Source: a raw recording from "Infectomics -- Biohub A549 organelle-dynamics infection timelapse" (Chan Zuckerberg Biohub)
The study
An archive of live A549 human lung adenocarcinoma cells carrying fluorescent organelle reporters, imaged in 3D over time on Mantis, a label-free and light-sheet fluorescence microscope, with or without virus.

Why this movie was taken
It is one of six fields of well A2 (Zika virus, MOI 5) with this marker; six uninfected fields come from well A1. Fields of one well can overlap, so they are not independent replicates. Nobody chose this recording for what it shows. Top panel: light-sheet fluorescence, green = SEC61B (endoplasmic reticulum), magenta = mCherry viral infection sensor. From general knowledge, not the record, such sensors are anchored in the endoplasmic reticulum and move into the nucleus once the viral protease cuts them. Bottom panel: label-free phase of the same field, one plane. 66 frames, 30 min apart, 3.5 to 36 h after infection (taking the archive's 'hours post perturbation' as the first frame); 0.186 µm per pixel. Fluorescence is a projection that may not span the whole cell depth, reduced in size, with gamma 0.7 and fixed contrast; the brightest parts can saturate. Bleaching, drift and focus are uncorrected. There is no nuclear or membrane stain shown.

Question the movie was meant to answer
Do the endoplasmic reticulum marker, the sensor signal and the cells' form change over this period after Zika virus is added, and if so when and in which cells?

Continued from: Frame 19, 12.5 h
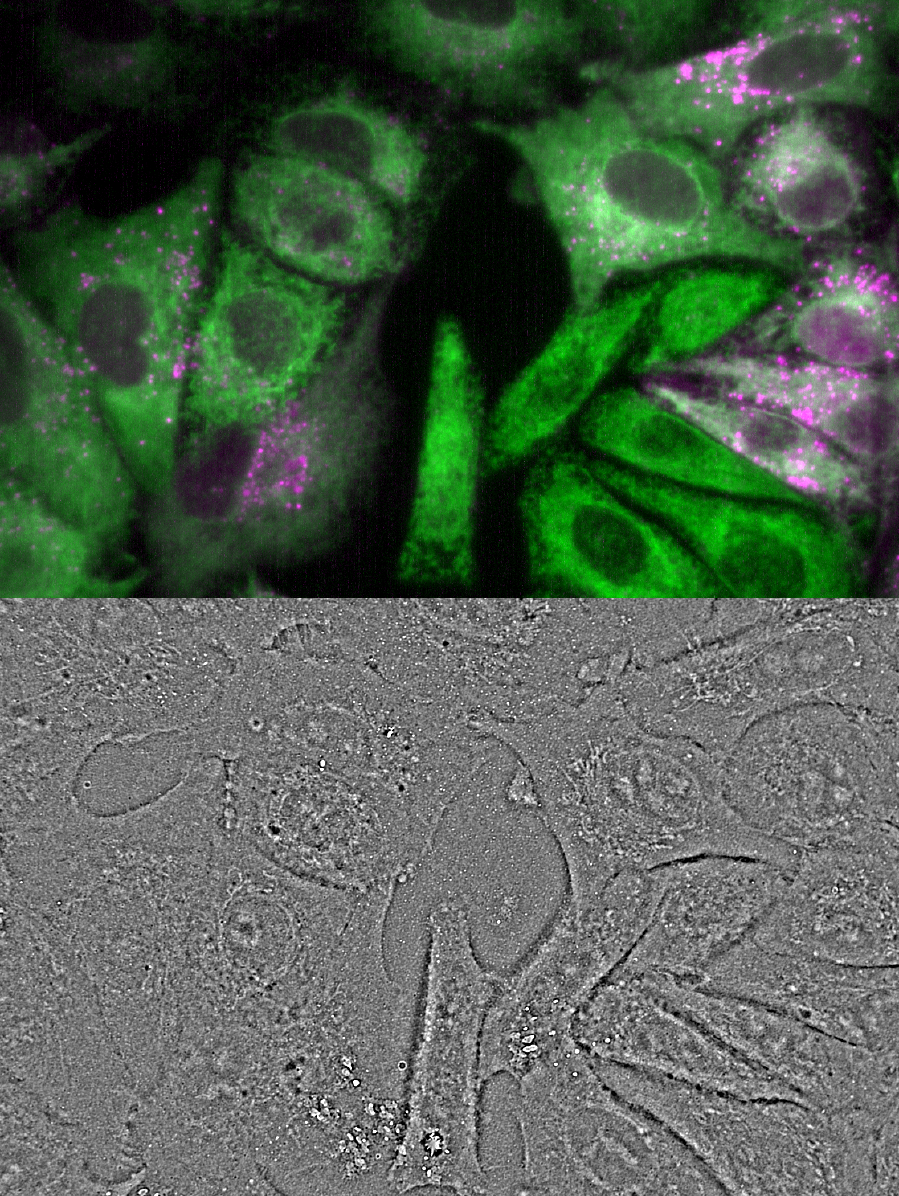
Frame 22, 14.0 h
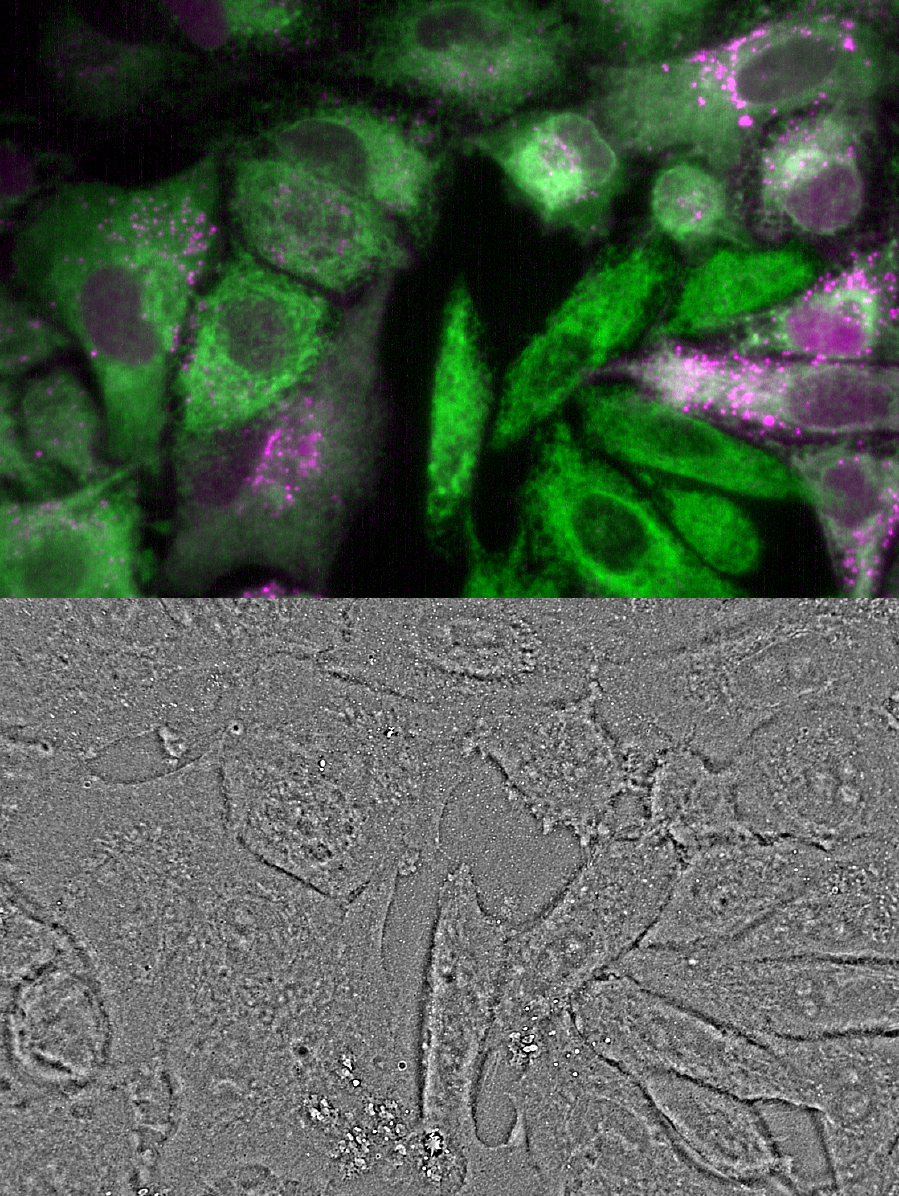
The bright upper right cell has probably divided, so cells here still cycle at 14 h. Its ER-rimmed nucleus has turned by 13.0 h, when its phase detail is already unclear. At 13.5 h, two small, blebbing SEC61B bodies replace the broad cell. No chromosome plate was caught, but by 14.0 h the larger body respreads around an ER-rimmed nucleus, which favors daughters over apoptotic fragments. The smaller stays round. At the left edge, a punctate cell also pulls in and rounds by 14.0 h.

The cells keep trading places. The earlier wedge cell slides back toward the right edge, and its sensor-rich neighbour now fills the wedge. The lower SEC61B-rich cell contracts, leaving bare space beside a compact oval body, and the column cell narrows as its base withdraws.

The right-edge nucleus flagged at 12.5 h now meets the test I set: its diffuse mCherry persists and brightens, while a nucleus partly in view at the top edge is only weakly tinted. This is the first reasonable evidence of viral protease cleavage, although sensor expression or focus could contribute. The flagged cell has not rounded, but its ER forms a bright arc against that nucleus, perhaps an early sign of remodelling.

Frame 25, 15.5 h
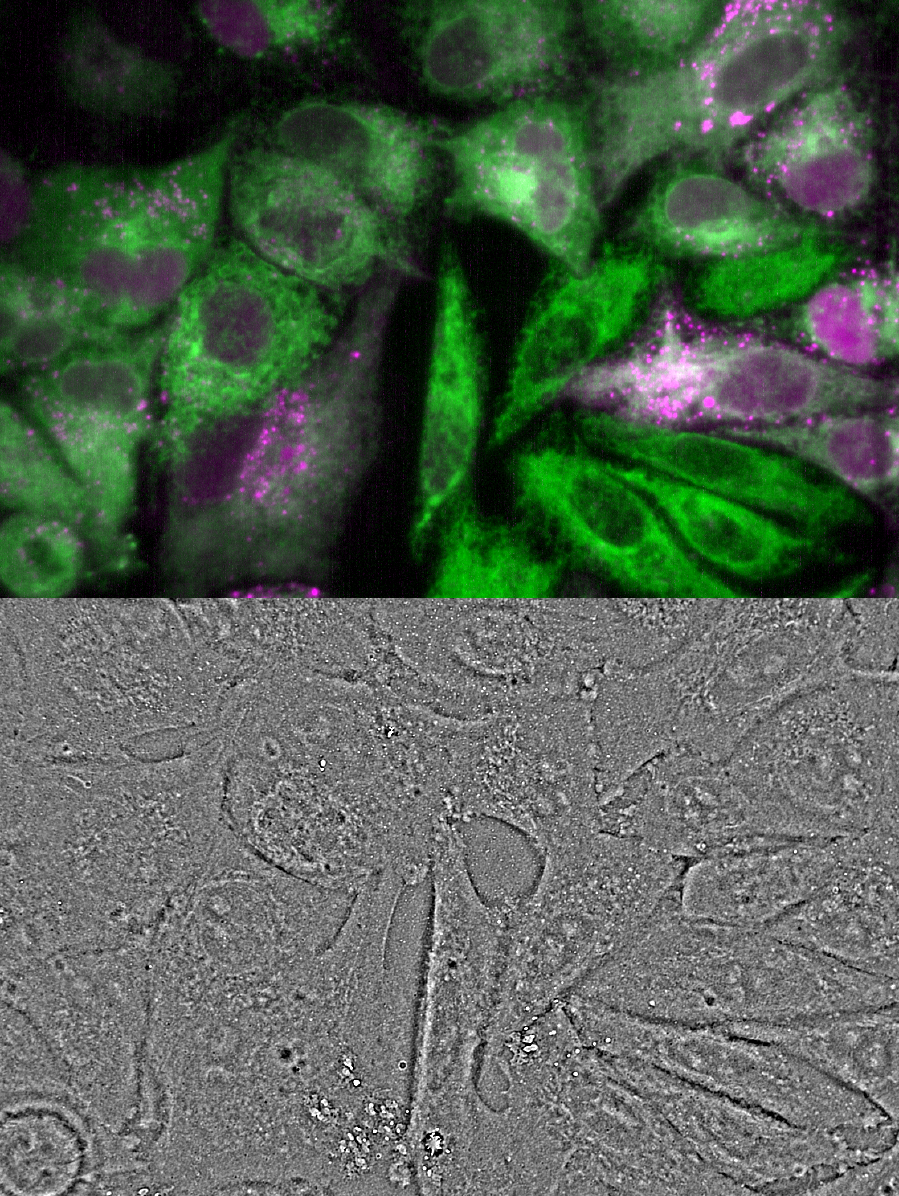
Viral protease activity and ER reorganisation now appear together for the first time. By 14.5 h the flagged right-edge nucleus is notched, with bright ER and puncta packed into the notch, and by 15.5 h its mCherry outshines most of its cytoplasm. The left-hand cell's tinted nucleus also bends around a bright ER patch. Nuclei ordinarily fold too, but sensor and ER changing in the same cells makes early viral remodelling plausible.

Other cells rebuild their interphase form. Both bodies from the upper right cell's probable division survive and respread, each around an ER-rimmed nucleus, which supports daughters over apoptotic fragments. The larger one's nucleus becomes lobed or split, perhaps through uneven chromosome segregation or overlap. The rounded left-edge cell gives way by 14.5–15.0 h to small cells with separate nuclei, probably daughters, and below them another rounds up by 15.5 h with no clear plate.

The compact oval body at the lower right shows an ER-rimmed nucleus and stretches into a spindle. The sensor-rich cell now filling the wedge, not its first occupant, gathers ER and puncta beside its nucleus while its arm shortens and broadens, so shape could explain that crowding.

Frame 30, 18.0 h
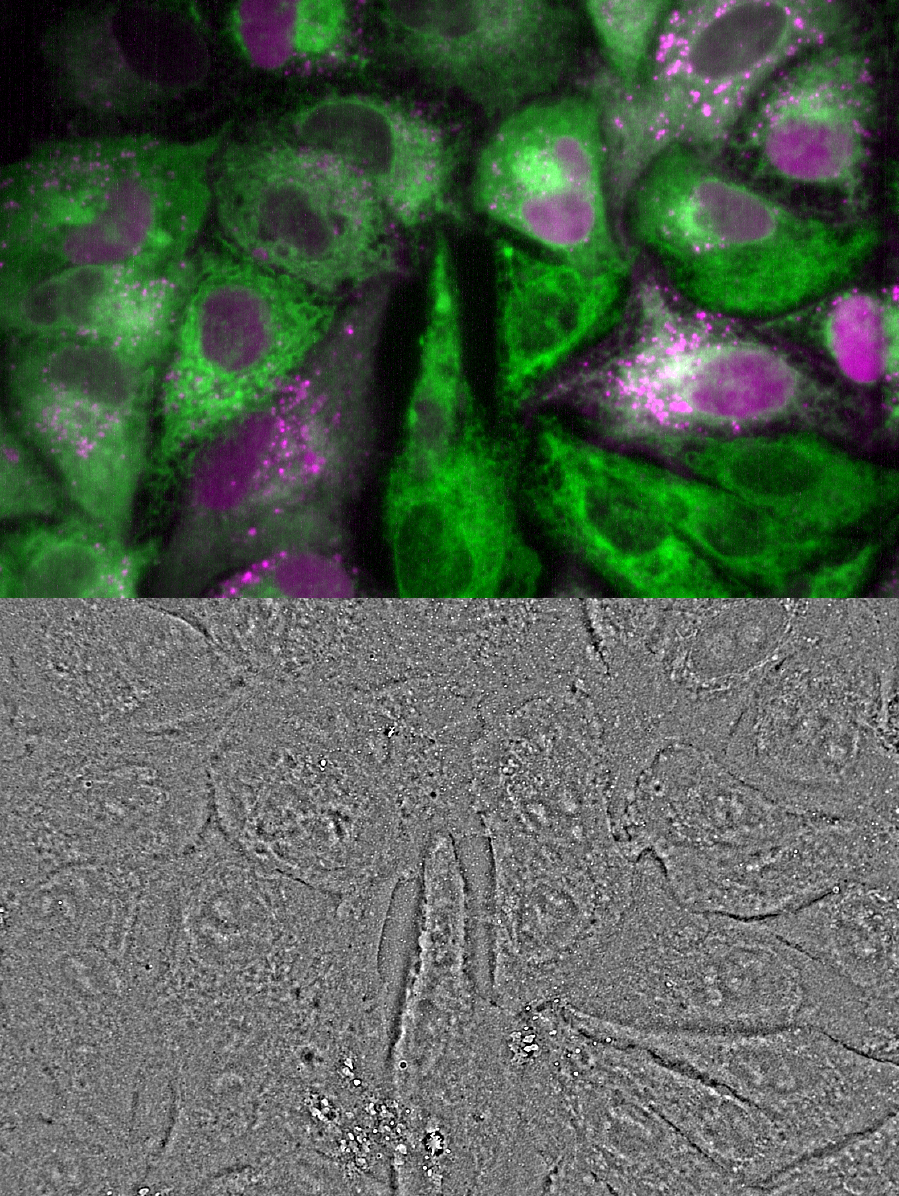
Viral protease activity now seems to be spreading to more of the cells that can report it. The present wedge cell's nucleus, only grey-tinted at 15.5 h, fills steadily with mCherry while its puncta persist, and the flagged right-edge nucleus stays brighter still. On the left, the flat low-SEC61B cell's nucleus, unchanged for the first twelve hours, begins to fill at about 17 h, as does that of the flattened lower compact cell. SEC61B-rich, sensor-poor neighbours stay dark, which cannot tell us whether they are infected.

In the lobed-nucleus cell, dense ER sits in the cleft beside a large and a small nuclear lobe. The left-hand cell keeps its irregular nucleus beside brighter ER, and a top-edge cell has a filled nucleus against a dense ER mass. In other work, most Zika-infected cells gather ER into one compartment beside a bean-shaped nucleus, commonly by 24 h [PMC8699624], so viral remodelling joins uneven segregation and overlap as an explanation. The wedge cell's ER cluster persists while its body stays broad, weakening my shape-only account.

Motility continues: the SEC61B-rich daughter spreads into an open ER mesh, narrowing the gap. The rounded lower-left cell is flat by 16.5 h, although no division was resolved.

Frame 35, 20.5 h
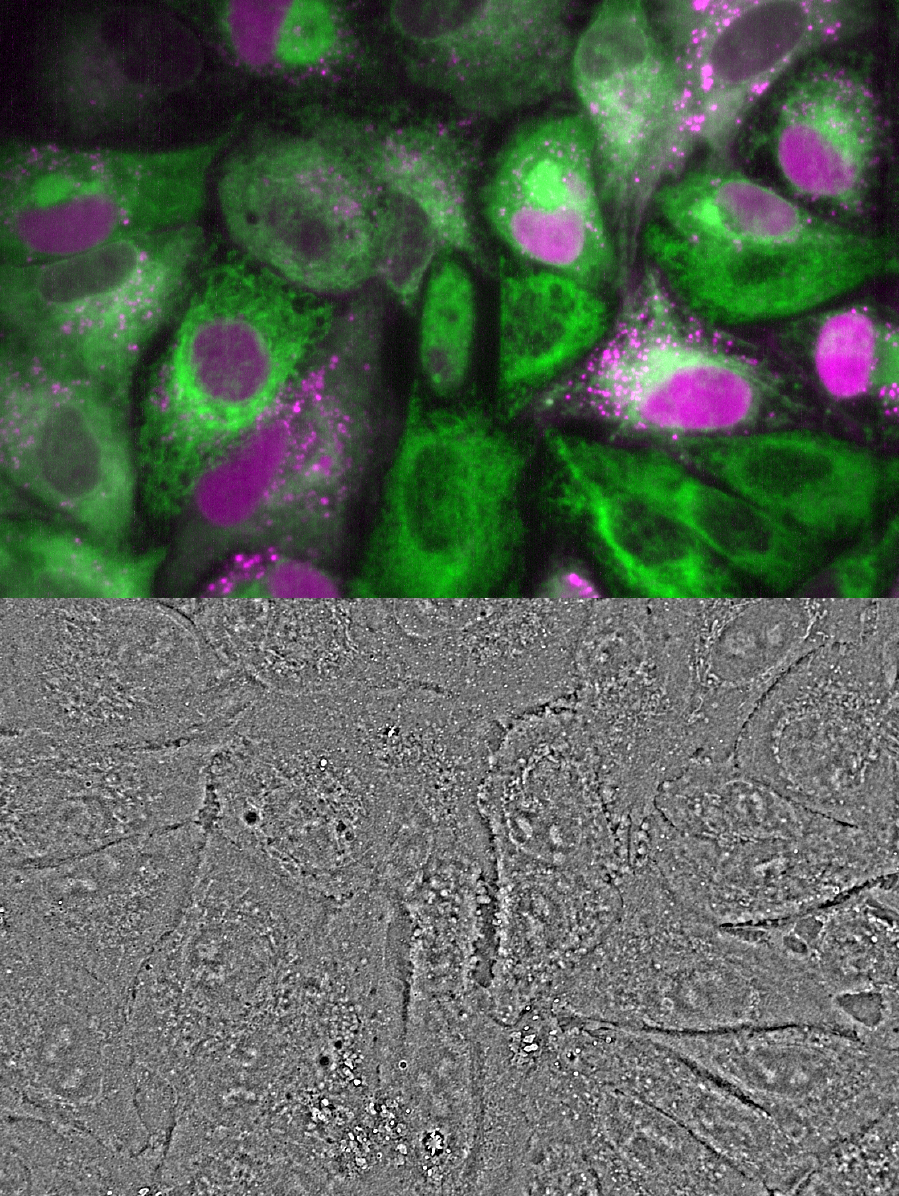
Viral protease activity and ER reorganisation now build up together, in the same sensor-positive cells. The wedge cell's nucleus fills steadily with mCherry until it outshines its cytoplasm, while its puncta scatter and its ER tightens into a cap against the nucleus. The flat low-SEC61B cell and the cell with the open ER mesh also keep filling; a small step in sensor signal at 18.5 h, shared by uninfected fields, does not account for this rise. In the lobed-nucleus cell, the ER condenses into a compact, bright mass; the large lobe brightens and the small one fades or is hidden. These fit Zika replication compartments, made of ER membrane, displacing the nucleus, though SEC61B cannot show viral RNA or protein.

The left-hand cell's nucleus, irregular at 17–18 h, becomes a smooth oval by 19–20 h with its ER patch still against it, so a patch need not keep a nucleus indented.

Response remains uneven: one upper-right cell has large puncta but a grey nucleus, so having sensor is not enough to fill it. Sensor-poor neighbours keep an open ER mesh.

The SEC61B-rich column cell withdraws its pointed tip by 19.0 h and shortens into an oval with a knobbly margin. It has almost no sensor, and others compacted earlier, so this cannot be credited to virus.

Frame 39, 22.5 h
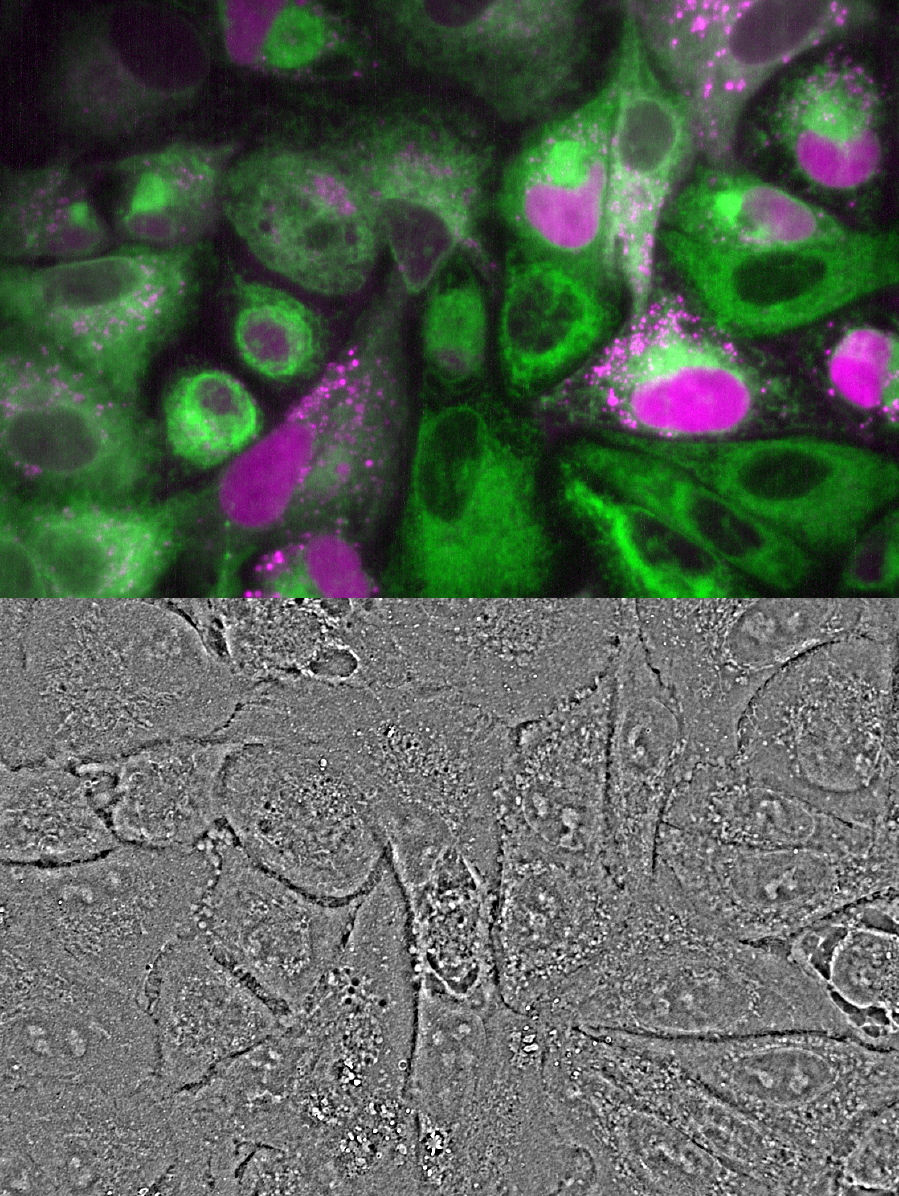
Two cells with signs of viral protease activity divide here, so whatever infection they carry has not stopped their cell cycle. The cell with an open ER mesh and mCherry-filled nucleus rounds up between 21.0 and 21.5 h on radiating retraction fibres. Its ER becomes folded sheets around a dark chromosome region, and its nuclear mCherry disperses. By 22.5 h two round daughters have rebuilt ER-rimmed nuclei that hold mCherry again, which fits cleaved sensor being reimported. In other work, the few Zika-infected cells seen in mitosis also looked normal [PMC8699624].

The left-hand cell with the dense ER patch also loses its nuclear mCherry by 21.5 h, when two such patches are visible. It rounds by 22.0 h and is replaced by two cells at 22.5 h, each with a patch. If these are replication compartments, both daughters probably inherited infection. Their nuclear signal is still weak, perhaps because reimport is incomplete.

Undivided sensor-positive cells keep remodelling: the lobed-nucleus cell and others at the right show deeper notches facing dense ER, strengthening the idea that these masses press on nuclei.

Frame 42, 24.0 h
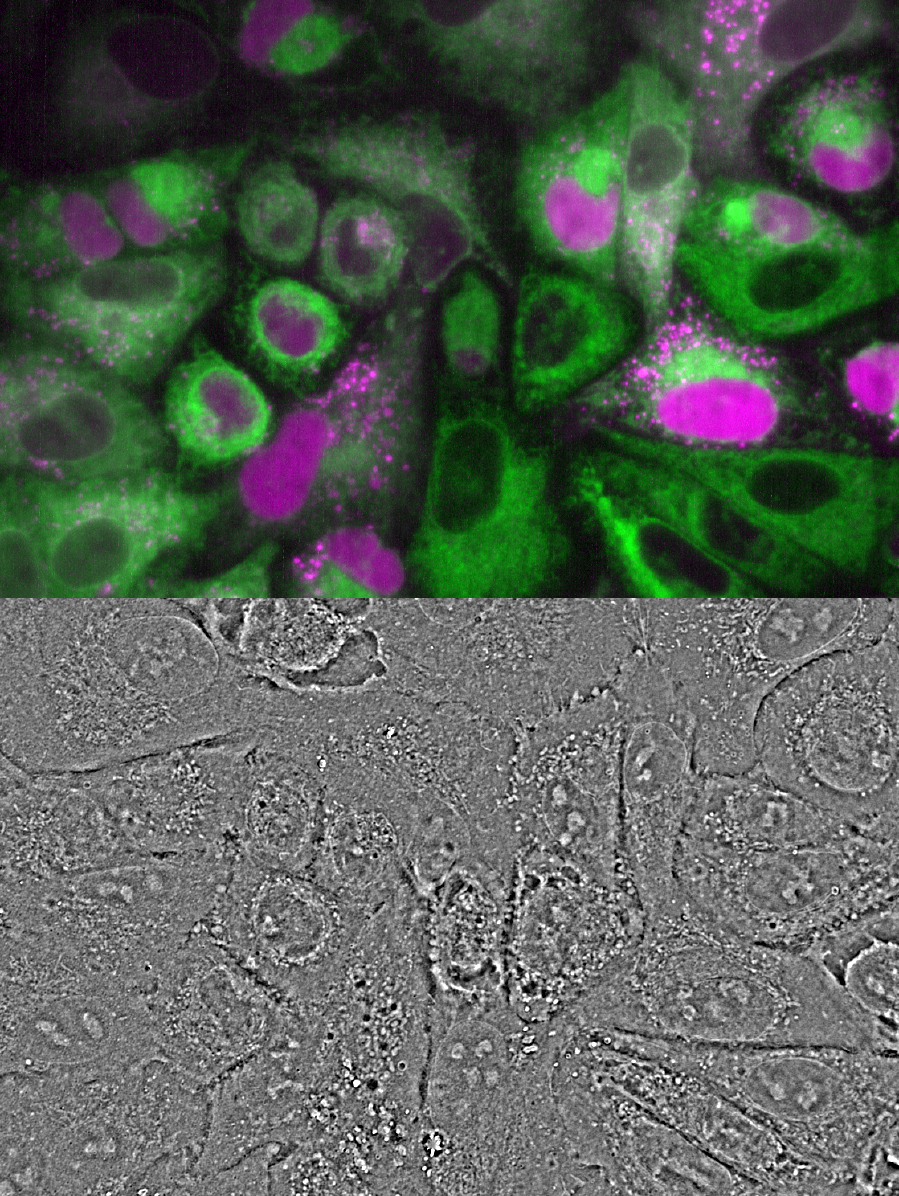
Division continues alongside viral protease activity, and the clearest advance is daughters refilling their nuclei with cleaved sensor. In the left-hand pair, both nuclei regain mCherry by 23.0 h and stay filled as the cells flatten side by side, supporting the reimport I suggested. The right daughter keeps a dense ER patch against its nucleus, but the left one's patch is no longer distinct, so my view that both inherited a replication compartment is now less secure. The other pair also spreads, with nuclei enlarging and ER reaching outward, though no compact patch has formed.

Between these pairs, a cell with mottled ER rounds up at 23.0 h around a dark chromosome region and forms two daughters by 23.5 h. Their nuclei are only weakly tinted at 24.0 h, so infection is uncertain.

The wedge and lobed-nucleus cells keep filled nuclei against dense ER, so that arrangement is stable. A sensor-poor cell beside the column cell thickens without such a mass, another reason not to read compaction as viral.

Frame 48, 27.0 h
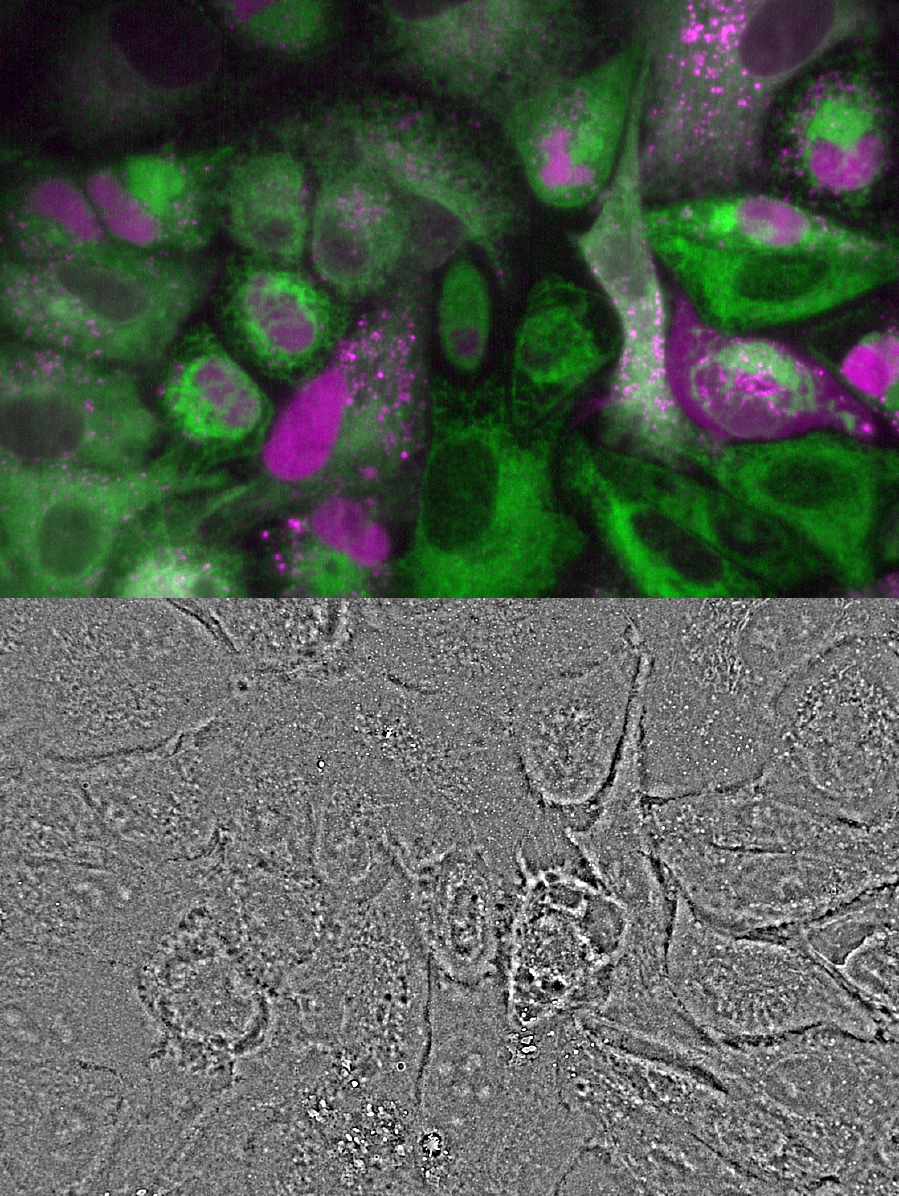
The brightest reporter cell, with the ER cap on its nucleus, abruptly loses its nuclear compartment. Its nuclear mCherry dims and turns patchy at 26.5 h, then by 27.0 h floods the cytoplasm while ER wraps a centre holding clustered puncta. Losing the envelope barrier would release cleaved sensor this way. Mitotic entry is likely, since two infected-looking cells earlier lost nuclear signal around rounding and nucleoli are no longer evident in phase. But this cell is still tapered and shows no chromosome plate, so pathological nuclear rupture remains possible.

Nuclear deformation spreads. The sensor-positive cell above it pulls in its margins, and ER fills a deepening notch until its nucleus looks bilobed. In the pair from the open-mesh cell, both filled nuclei become furrowed into lobes, so daughters that began round are changing shape too. The elongated, puncta-bearing neighbour slides down into the gap, its nucleus still only faintly tinted, and a top-edge reporter cell dims.

The sensor-poor cell beside the column cell deteriorates further: its ER collapses inward, leaving ER-poor compartments behind thin strands, and its nucleus becomes indistinct. Vacuolation or early death is possible, but its infection is unreadable.

